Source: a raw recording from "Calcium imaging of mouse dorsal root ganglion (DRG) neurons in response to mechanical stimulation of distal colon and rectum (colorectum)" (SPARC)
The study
The authors image whole thoracolumbar and lumbosacral DRGs ex vivo, still connected to the colorectum, while the gut is distended, its lining is sheared by fluid flow, or chemicals are perfused, to characterise colorectal afferents and locate their cell bodies.

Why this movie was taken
It is one of many recordings in a collection covering different ganglia, animals and stimuli, and was not chosen for what it shows. It films the L2 DRG of a male mouse (20.7 weeks, zymosan group; the record does not explain the grouping). VGLUT2 sensory neurons express GCaMP6f, which brightens when calcium rises. The stimulus, read from the file name, is mucosal shear; onset times are not recorded. Widefield, 175 frames, 0 to 34.8 s (about 0.2 s apart), one frame kept in 12 of 2100, so brief events can be missed. Scale unknown; the record's pixel size and frame rate do not fit this file. Top: fluorescence as deposited, reduced in size. Bottom: same field, aligned, each spot's rise over its baseline relative to its surroundings (black none, white 4%), lightly smoothed. It hides field-wide changes; focus shifts, movement or debris can light it up, and rings or crescents are probably dust. Only a small share of DRG neurons serve the colon.

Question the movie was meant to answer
Do any neurons in this ganglion change their calcium signal during colorectal mucosal shear, and if so, where and when?

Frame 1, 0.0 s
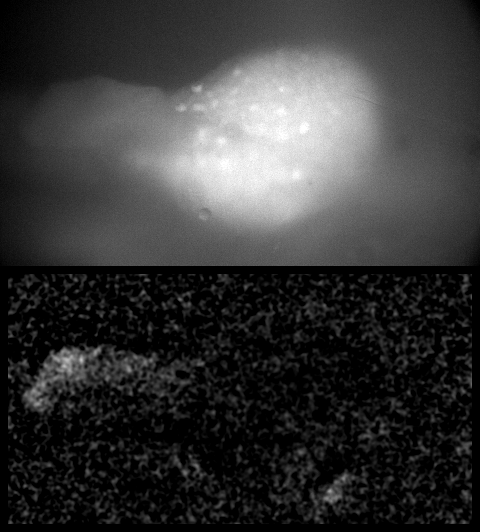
The L2 ganglion houses the cell bodies of sensory neurons whose axons run one way to peripheral targets, including the colorectum, and the other way to the spinal cord. When flow shears the mucosa, mechanically sensitive endings may depolarise and fire. Spikes reaching the ganglion can invade the soma and open voltage-gated calcium channels, so GCaMP6f in VGLUT2 neurons should brighten quickly and then fade over about a second as calcium is cleared. The recording asks whether any soma does this during shear; because few DRG neurons serve the colon, a real response would probably involve only one or a few cells.

At the start, the ganglion glows diffusely from overlapping, out-of-focus neurons, and a dozen or more somata stand out, several clustered where the ganglion narrows toward a dimmer lobe, probably nerve or root. Their steady brightness could mean strong reporter expression, a superficial position, or high resting calcium, perhaps from injury; it is not evidence of firing. No soma-sized rise is distinct in the baseline-relative map. The dim lobe and a patch at the ganglion's lower margin are weakly raised, but such broad, edge-following signals more likely reflect tissue movement, focus or the overall light level than neuronal calcium. Whether shear has begun is unknown.

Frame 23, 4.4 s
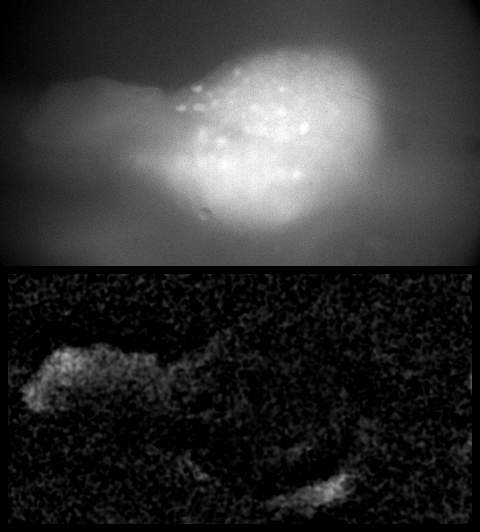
No neuron in the ganglion shows a resolvable calcium response over these 4.4 s. The bright somata near the narrowing and across the ganglion keep their steady glow, and none produces a compact, cell-sized rise in the baseline-relative map. Their brightness therefore still gives no sign of shear-evoked firing, although a weak or very brief transient, or one in a deep soma blurred by overlying tissue, could be missed.

The ganglion's lower margin does change, but not as a neuron would. Its raised patch spreads into a band along the edge by 1.4 s, shrinks by about 3.0 s, and extends again by 4.4 s; when it is small, a faint patch inside the margin tends to strengthen. This exchange across an edge suggests the ganglion is rocking or shifting in focus, perhaps from bath flow or tugging through its attached nerve. The neighbouring lobe stays broadly raised without a distinct onset. Its fluorescence is steady to within about 2%, and its small dip near 4 s is shared by the empty bath, so its axons give no sign of a burst of spikes. Whether shear has begun remains unknown.

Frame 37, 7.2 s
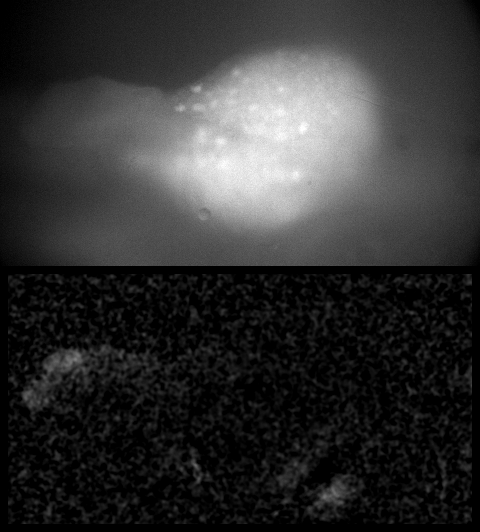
Still no neuron in the ganglion shows a resolvable calcium response. Neither the bright somata near the narrowing nor those across the ganglion produce a compact rise that appears and then decays, so there is no sign here that shear-evoked spikes are reaching a visible cell body.

The main change comes at the end: the whole field dims together from about 6.8 s. By 7.2 s the ganglion has lost about 4% of its light, the dim lobe about 11% and the empty bath 8 to 9%. Bath without cells cannot report calcium, so this is a change in light reaching the camera. Fluid from the shear flow disturbing the bath above the tissue is one possible cause, which would make it a hint of flow onset, but that is a guess. The neighbouring lobe's raised signal falls away with this dimming, so its loss needs neither axonal calcium clearance nor movement of the lobe.

The tissue itself also keeps shifting. Between 4.6 and 5.4 s the somata slide sideways by less than a tenth of a soma's width. The raised band along the lower margin peaks at about 4.8 s, nearly vanishes by 5.4 to 5.8 s, returns by 6.8 s and shrinks again at 7.2 s, which strengthens the rocking or refocusing explanation. An excised preparation has no breathing or heartbeat, so perfusion flow or pull through the attached tissue is a likelier driver.

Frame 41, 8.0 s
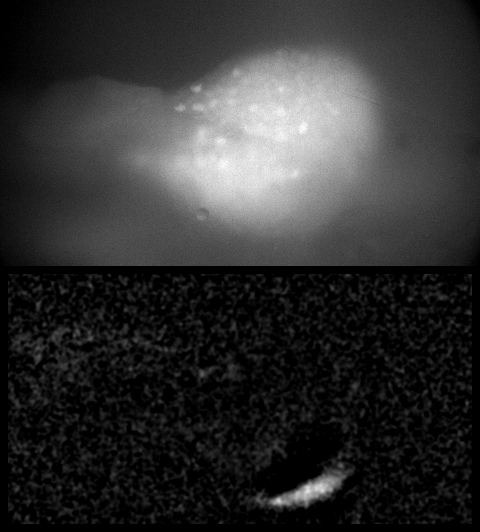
The ganglion's lower flank abruptly shifts or tilts out of focus while the whole field continues to dim. The raised zone just inside the margin strengthens to 7.6 s, then gives way by 8.0 s to a strong crescent along the edge beside a darkened zone. The margin itself becomes hazy, and a bright soma near it dims and blurs. Such a paired gain and loss across an edge means displaced or defocused light, not neurons firing. The jump is sharper than the earlier rocking and follows the start of the dimming by about a second, so one disturbance, perhaps the shear flow, may drive both; its onset remains unknown.

Two small, faint rises also appear among the somata near the narrowing: one from about 7.4 to 7.6 s, its neighbour by 7.8 s, both still present at 8.0 s. They are the first roughly cell-sized candidates for calcium entry, but they barely exceed noise and overlap the movement, so refocusing could explain them. By 8.0 s the ganglion has lost about 6% of its light, the neighbouring lobe about 17% and the empty bath 12 to 15%. The lobe's fading rise therefore tracks the light level rather than its axons.

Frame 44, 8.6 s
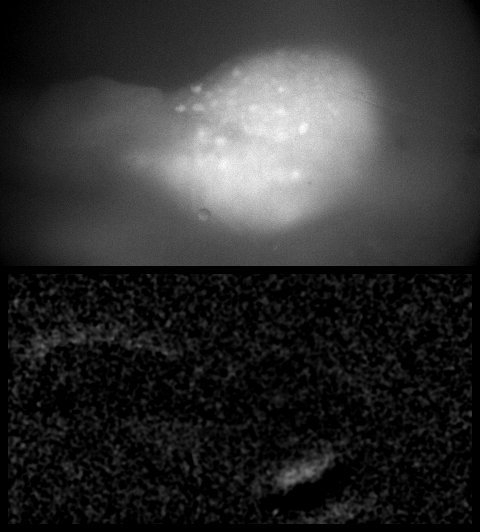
The ganglion's lower flank swings back and slightly past its resting position or focus. The edge crescent is still strong at 8.2 s, collapses to a small patch by 8.4 s, and reverses by 8.6 s, with the raised zone now inside the margin and a darkened one along the edge. The margin and the soma near it, blurred at 8.0 s, are sharp again, so that soma's dimming and recovery came from focus, not calcium. A displacement that reverses in under a second suggests a brief tug or pressure pulse on the tissue rather than a lasting push.

The two faint candidates near the narrowing weaken at 8.2 s and merge into the noise by 8.4 s. A life of under about a second would suit a small GCaMP6f transient, but they vanish as the tissue returns, which favours refocusing. No neuron yet shows a convincing response.

The field is still losing light, which darkens the dim lobe proportionally more than its surroundings. The strip that now remains along the lobe's upper edge lies just outside it and reflects that contrast, not axonal calcium or a visible movement of the lobe.

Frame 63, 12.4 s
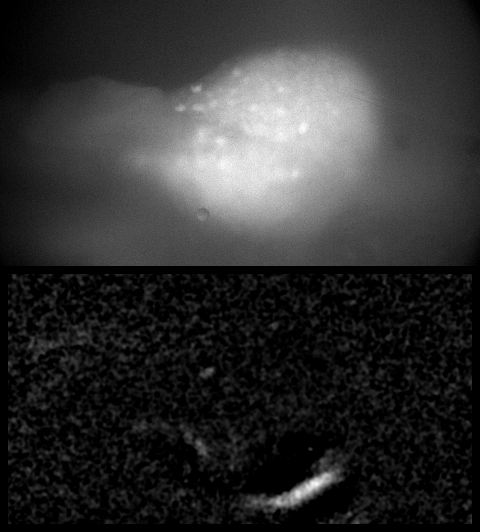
The ganglion's lower flank keeps rocking, and by 12.4 s it is displaced or defocused again much as at 8.0 s. The raised zone lies inside the margin until 9.2 s. At 9.4 s the flank jumps: a strong crescent appears along the edge, the margin turns hazy and the soma near it dims. It jumps again, less strongly, at 10.6 s. The edge signal almost disappears at 11.8 s, then returns at 12.4 s as a strong crescent with the margin hazy. Jumps at 8.0, 9.4, 10.6 and 12.4 s show no fixed period, so irregular tugs or flow pulses are likelier than a rhythm. A streak at the tapering lower flank comes and goes and is probably edge movement too.

The field's dimming levels off by about 10 s, with the ganglion near 8% below its starting brightness. Bath, lobe and ganglion then brighten together at 12.2 s, just before the flank jumps, and the strip along the lobe's upper edge fades as they do, so it follows the light and does not show the lobe moving.

One compact, cell-sized rise stands out at 12.4 s among the somata near the narrowing, where the earlier candidates lay. It is absent at 11.8 s. Appearing again with a jump favours refocusing, but a pulse that both moves tissue and excites an afferent remains possible; its decay after the tissue settles would help decide.

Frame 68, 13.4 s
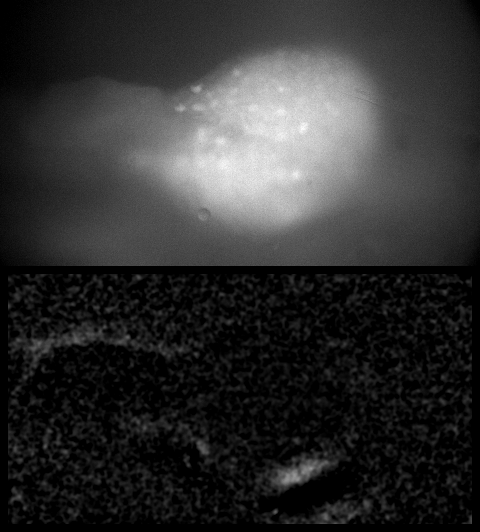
The rise near the narrowing now looks less like a neuron's calcium response. It holds at 12.6 s, just as the flank's edge crescent and the streak on the tapering flank are strongest, then sinks into the noise by 12.8 s. In other neurons, somatic GCaMP6f usually fades over several hundred milliseconds or more, so a drop this complete within about 0.2 s fits a soma moving out of focus better than calcium being cleared. A small transient decaying beneath the noise cannot be excluded.

The ganglion meanwhile recoils as it did after 8.0 s. The crescent weakens unevenly through 13.0 s, and by 13.2 to 13.4 s the raised zone lies inside the margin with a darkened band along the edge, while the margin and nearby soma sharpen again. The brief brightening of the whole field at 12.2 s also subsides over this second, in empty bath as well as tissue. The strip along the neighbouring lobe's upper edge returns as the light falls, so it says nothing about axonal calcium or about how the lobe is linked to the ganglion.

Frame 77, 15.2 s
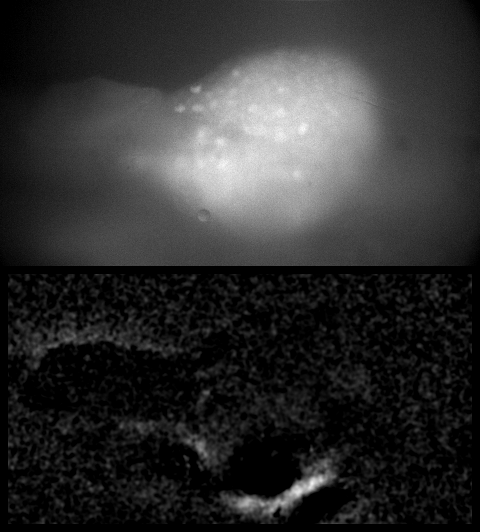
A neuron just inside the narrowing may be starting to admit calcium while the ganglion rocks more often. A faint, roughly cell-sized rise appears there by 13.8 to 14.0 s and persists to 14.6 s at about 1 to 2% above its surroundings. It outlasts the flank's recoil, and the neighbouring somata move by much less than a tenth of a soma's width over that time, so it is less tied to movement than the candidates at 8 and 12.4 s. It is nearly lost at 14.8 to 15.0 s as the flank jumps and reappears, elongated, by 15.2 s. With a signal this small and interrupted, calcium entry is plausible but not established.

The lower flank jumps by 14.0 s, recoils by 14.4 to 14.6 s, then jumps again by 14.8 s and further by 15.2 s. At 15.2 s the darkened zone reaches well into the lower ganglion and the margin and its nearby soma blur. Several mid-ganglion somata look crisper without compact rises in the map. Tilt through the focal plane explains this better than firing; irregular flow or pulling on the attached tissue is a probable cause.

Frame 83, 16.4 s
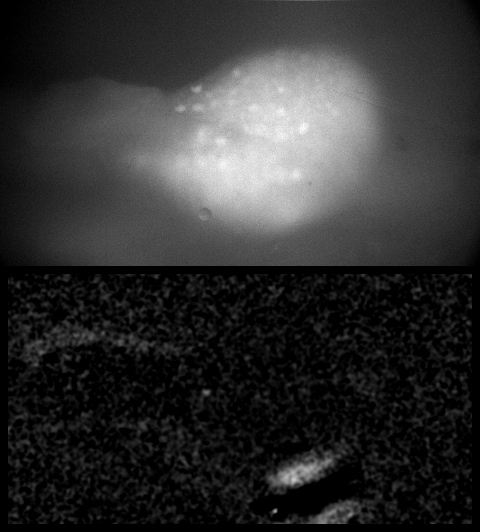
One neuron just inside the narrowing now gives the strongest candidate for a calcium response so far. The elongated rise there at 15.2 s tightens into a compact, cell-sized spot by 15.4 s, in the same place as the faint rise at 14.0 to 14.6 s. It brightens to about 3 to 4% above its surroundings at 15.8 s, and fades gradually through 16.2 s, remaining visible at 16.4 s. Rising over a few tenths of a second and fading more gradually suits GCaMP6f reporting a brief burst of spikes invading the soma.

Movement fits less well. The somata around it step by well under a tenth of a soma's width at 15.2 s, then stay put to within about a fortieth while this cell keeps brightening, and the bright soma beside it does not change in step. The lower flank swings back between 15.4 and 15.6 s and the tapering flank's streak returns at 15.8 to 16.2 s, so some optical contribution cannot be excluded. Without knowing shear onset, neither colonic origin nor shear sensitivity can be assigned. No other soma shows a comparable rise.

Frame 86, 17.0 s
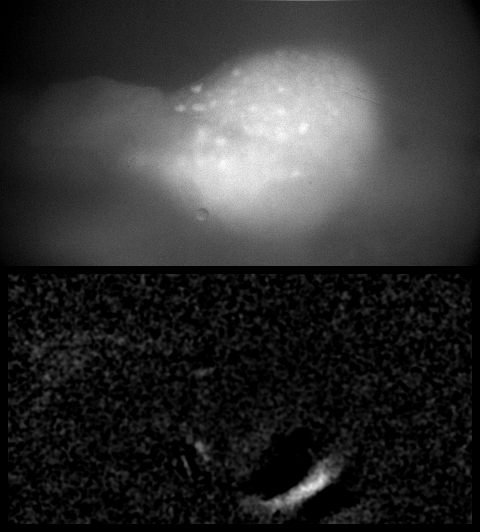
The candidate neuron just inside the narrowing completes its fade. Its spot is still visible at 16.4 s, slightly stretched and weaker at 16.6 s, and barely above noise by 16.8 s, about a second after its peak. That slow decline suits calcium being cleared after a small burst. Most of it came before the flank's next big jump, while the somata around the cell held still, so movement is a poor explanation. One small event cannot show that this cell responds to shear.

The whole field brightens meanwhile: between 16.2 and 17.0 s the empty bath gains about 7 to 9% and the ganglion about 2%. The candidate falls as the light rises, so it does not follow this change, and the fading line along the neighbouring lobe's edge reflects the light, not axons.

The ganglion then tilts or shifts again. The flank's raised zone starts to shrink at 16.8 s, and by 17.0 s a strong crescent lies along the edge, the margin is hazy and its nearby soma dims. A faint elongated rise appears with this jump on a soma near the narrowing, whose image also looks stretched, and a streak sharpens on the tapering flank. Both probably reflect motion.

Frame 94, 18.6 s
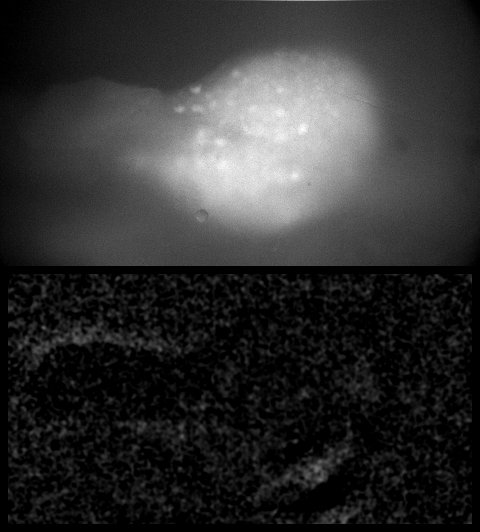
No neuron shows a convincing new calcium response; the ganglion goes through another, more complex bout of movement. The crescent on its lower flank holds through 17.2 s, is almost gone by 17.6 s, gives way to a raised zone inside a darkened edge at 17.8 to 18.0 s, then reappears more weakly at 18.4 s and fades by 18.6 s. The soma near that margin is sharp again by then, as expected from refocusing.

A soma near the narrowing shows the same faint, elongated rise twice, at 17.0 to 17.2 s and again at 18.0 s, each time alongside a rise on the tapering flank and neither time with a gradual decay. Movement therefore explains it better than spikes. It is a different cell from the 15.8 s candidate, a couple of soma widths away. That candidate reaches only about 1% as the surrounding somata shift by about a twentieth of a soma's width near 18.0 to 18.4 s, a larger shift than the one before its main rise. This supports calcium, not movement, as the source of that rise.

The field's brightening peaks at 17.4 s and reverses by about 18.2 s in bath, lobe and ganglion alike, and the line along the neighbouring lobe's upper edge returns with the lower light.

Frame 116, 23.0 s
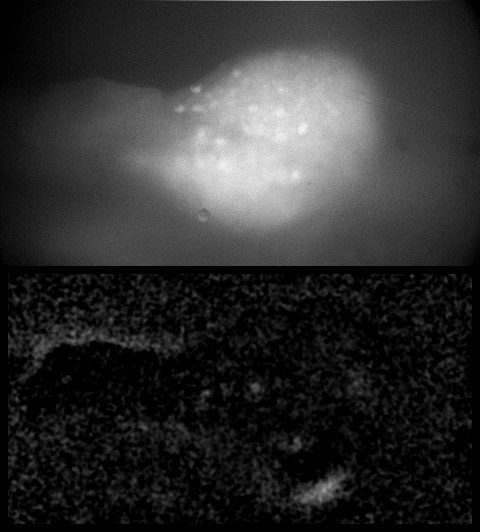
The candidate neuron just inside the narrowing brightens again, which makes a real calcium response in this cell more likely. It shows only faint streaks until 21.6 s. A compact spot then forms in the same place as at 15.8 s by 21.8 to 22.0 s, peaks at about 2 to 3% above its surroundings near 22.4 s, and is still raised at 23.0 s. The somata around it stay put to within a few hundredths of a soma's width and keep the same sharpness throughout, so local displacement is a poor explanation. A rise over about half a second that outlasts its peak suits repeated spikes loading the soma with calcium.

A mid-ganglion soma also becomes a possible responder. It rises by about 1.5% near 21.2 s, falls back by 22.2 s, and by 23.0 s shows a rounder, cell-sized rise away from any tissue edge. A gradual decay would favour spikes. The soma near the lower margin also rises faintly, more probably through refocusing.

The flank's crescent is strong at 20.0 s, is back by 21.2 to 21.6 s and again, smaller, at 23.0 s, so mechanical disturbance of the flank continues. Shear onset and colonic origin remain unknown.

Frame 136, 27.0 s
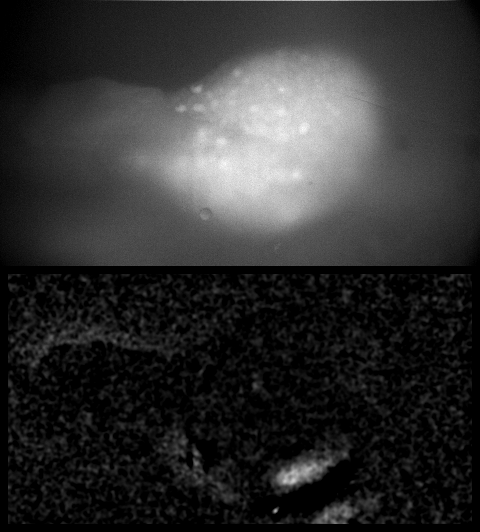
The neuron just inside the narrowing clears its signal over about two seconds, as a soma would after a burst of spikes. It stays about 2% above its surroundings until 24.0 s and returns to baseline between about 24.6 and 25.2 s, while the somata around it hold still. This decline ends well before the tissue's next jump, so refocusing does not account for it. The faint patch that lingers nearby belongs to the adjacent bright soma.

The mid-ganglion soma behaves differently. Its spot is strongest at about 2% near 23.8 s, declines to less than 1% by 25.8 s, then partly recovers by 26.6 s and looks weaker again in the map at 27.0 s. The first decline could be slow calcium clearance and the recovery renewed firing, but a signal this small could also follow slow focus drift. It is a weaker candidate than the neuron at the narrowing.

The ganglion is relatively quiet until about 25.6 s. A raised zone then forms inside its lower flank by 26.4 s and intensifies by 27.0 s beside a dark band. The somata slide sideways by just under a tenth of a soma's width between 26.4 and 27.0 s, and the tapering flank is disturbed. The whole field starts to brighten at 27.0 s, which fades the line along the lobe's edge.

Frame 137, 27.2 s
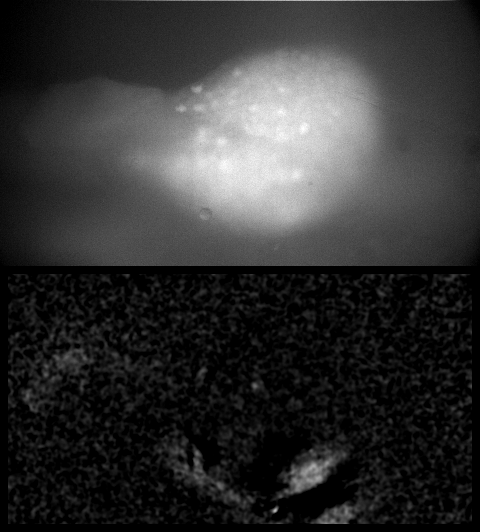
The whole field brightens abruptly while the ganglion tilts, and neither change is neuronal. Within 0.2 s the empty bath gains about 8 to 11% and the ganglion about 3%, so light reaching the camera is recovering. The disturbance that dimmed the field since about 7 s may be ending, perhaps with the flow, though nothing in the frames identifies it.

The mid-ganglion soma's spot becomes slightly tighter and brighter, while an elongated rise reappears on a soma near the narrowing, the one whose earlier rises coincided with flank jumps. Several mid-ganglion somata also look crisper, whereas the one near the lower margin softens, as expected if one part of the tissue enters focus while another leaves it. Refocusing therefore probably explains both rises, though renewed calcium entry in the mid-ganglion soma is not excluded in so small a signal.

The raised zone inside the lower flank weakens and a darkened area spreads above it, while the disturbance on the tapering flank lengthens along its edge. The neighbouring lobe's edge line breaks up into a broader patch as the light returns, so the patch is no evidence that the lobe moves. No convincing shear response is visible.

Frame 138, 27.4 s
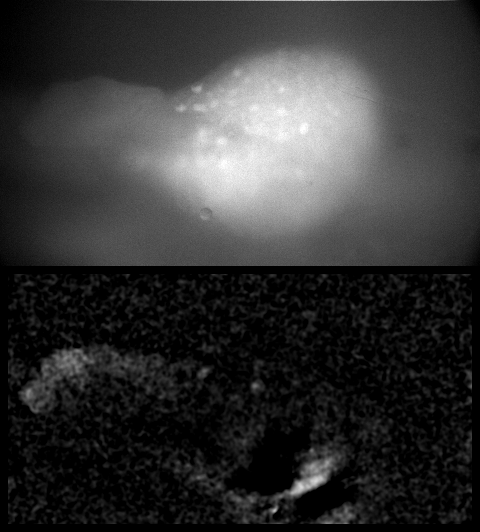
The field's light keeps recovering while the ganglion's lower flank swings again. Empty bath, lobe and ganglion brighten in the same 0.2 s step. The neighbouring lobe, probably nerve or root, grows into a broad rise along its upper border and rounded far end because a shared gain in light is proportionally largest in dim tissue. Many axons firing together could raise calcium there, but they could not brighten the bath.

The flank does move: its margin turns hazy, the soma near it almost disappears into the glow, and the darkened zone beside the edge signal enlarges. The mid-ganglion soma keeps its small spot, and the rise near the narrowing becomes more compact. Somata there also look stretched sideways, and this cell has risen with flank jumps before, so displacement remains likelier than calcium entry. The disturbance on the tapering flank has largely faded. The neuron that brightened at 15.8 and 22.4 s stays at baseline. No neuron shows a convincing shear response in this step.

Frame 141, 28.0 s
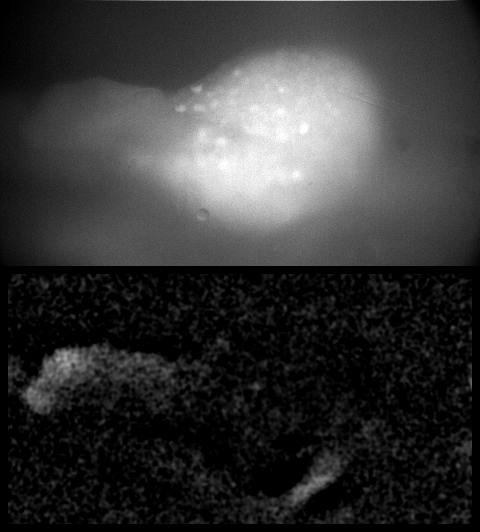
The ganglion's lower flank is vibrating faster than I had described. The soma near the lower margin is blurred at 27.4 s, visible at 27.6 s, dim again at 27.8 s and sharp at 28.0 s, with the margin's haze changing in step. Calcium clearance and re-entry would hardly alternate like this along with edge focus, so this is movement. With a frame only every 0.2 s, some of the slower, irregular rocking I described earlier may be undersampled faster motion.

The rise near the narrowing is barely above noise by 27.8 s, as expected of the movement-linked soma. The mid-ganglion soma's spot instead fades smoothly through the flank's swings, from about 2% at 27.4 s to about 1.4% at 28.0 s. That could be calcium clearance, but the overall light is also settling, so slow refocusing cannot be excluded.

By 27.6 s the bath and all the tissue are back within about 1% of their brightness before 7 s. The neighbouring lobe's rise fills in toward the ganglion as this recovery completes and returns to its opening pattern, so it reports the light level, with no sign of sustained axonal calcium or a lasting displacement.

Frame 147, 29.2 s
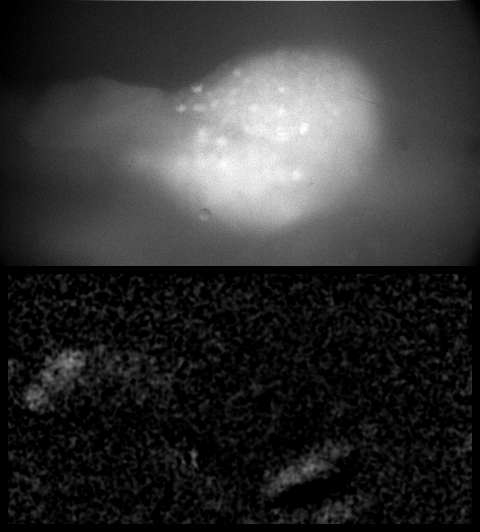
The ganglion settles after its rapid swings, and none of its neurons shows a new calcium response as the movement eases. The lower flank recoils within 0.2 s: the edge crescent at 28.0 s is replaced by a raised zone inside a darkened margin, which holds through 28.8 s and strengthens by 29.2 s. The soma near that margin looks softer again by then, so a small tilt or focus shift probably remains. The mid-ganglion soma's spot sinks close to the noise by about 28.4 s, roughly a second after it was brightest. That pace would suit calcium clearance, but so small a signal cannot be assigned to spikes.

The whole field loses light again: by 29.2 s the empty bath and the neighbouring lobe are about 6% and 8% dimmer than at 28.0 s. The lobe's rise shrinks with it, first beside the ganglion, where the tissue is brighter and proportionally less affected, and last at the dim far end. No calcium clearance or tissue easing is needed to explain this.

A thin streak persists on the tapering flank, too narrow for a soma and probably an edge or dust artefact.

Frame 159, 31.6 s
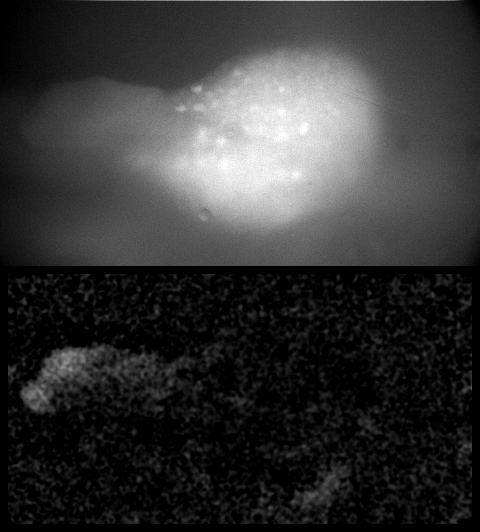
No soma in the ganglion shows a calcium response while the field dims further and then brightens again. The empty bath reaches its minimum near 30.4 s, about 10% below its early level, and recovers to within about 3% by 31.2 to 31.6 s. The neighbouring lobe, probably nerve or root, follows the same course: its rise retreats to a faint trace at the far end by 30.4 to 30.8 s, spreads along most of the lobe by 31.2 s and reaches the narrowing by 31.6 s. Synchronous axonal calcium entry could brighten a nerve this broadly, but it would not brighten cell-free bath with the same timing. The apparent spread toward the ganglion is therefore no sign of conduction along the axons.

The ganglion's lower flank also changes: its raised zone, nearly gone at 30.4 s and back inside a thin dark margin at 30.8 s, shifts outward to the edge by 31.2 s, so some tilt or refocusing continues there.

Faint patches near the narrowing and mid-ganglion at 31.6 s are diffuse and barely exceed noise, so they are not candidate neurons. The tapering flank's streak has gone by 29.6 s, as expected of an edge artefact.

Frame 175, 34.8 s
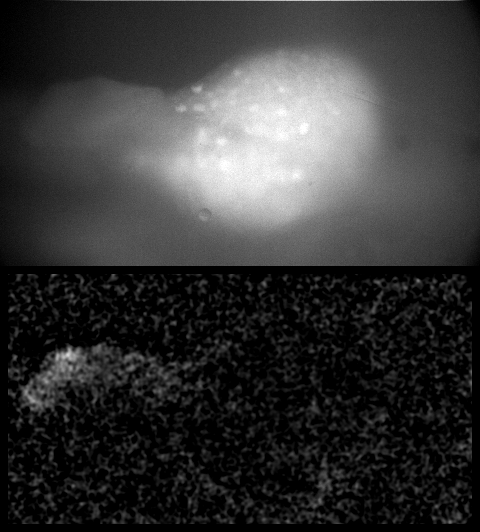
No neuron in the ganglion shows a convincing calcium response before the recording ends. The bright somata keep their steady glow. The mid-ganglion soma that was raised from 23 s shows a small, compact spot again at about 32.6 to 33.2 s, roughly 1% above its surroundings, then loses it; this is too weak to read as calcium entry. A faint speck beside a bright mid-ganglion soma at 33.8 to 34.2 s barely exceeds noise.

The lower flank keeps rocking, but more gently. Its edge signal fades by 32.2 s, returns at 32.6 s, moves inside a darkened margin by 33.2 s, then spreads and weakens. The neighbouring lobe stays broadly raised because the whole field has regained its early brightness, bath included; its axons give no sign of sustained calcium.

Overall, the neuron just inside the narrowing, which brightened at about 15.8 s and again at 22.4 s, is the best candidate, and repetition in one place without matching local movement makes calcium its likelier source. The movie still cannot tie it to shear or to the colon without onset times, and finer sampling would be needed to rule out weak or brief responses elsewhere.

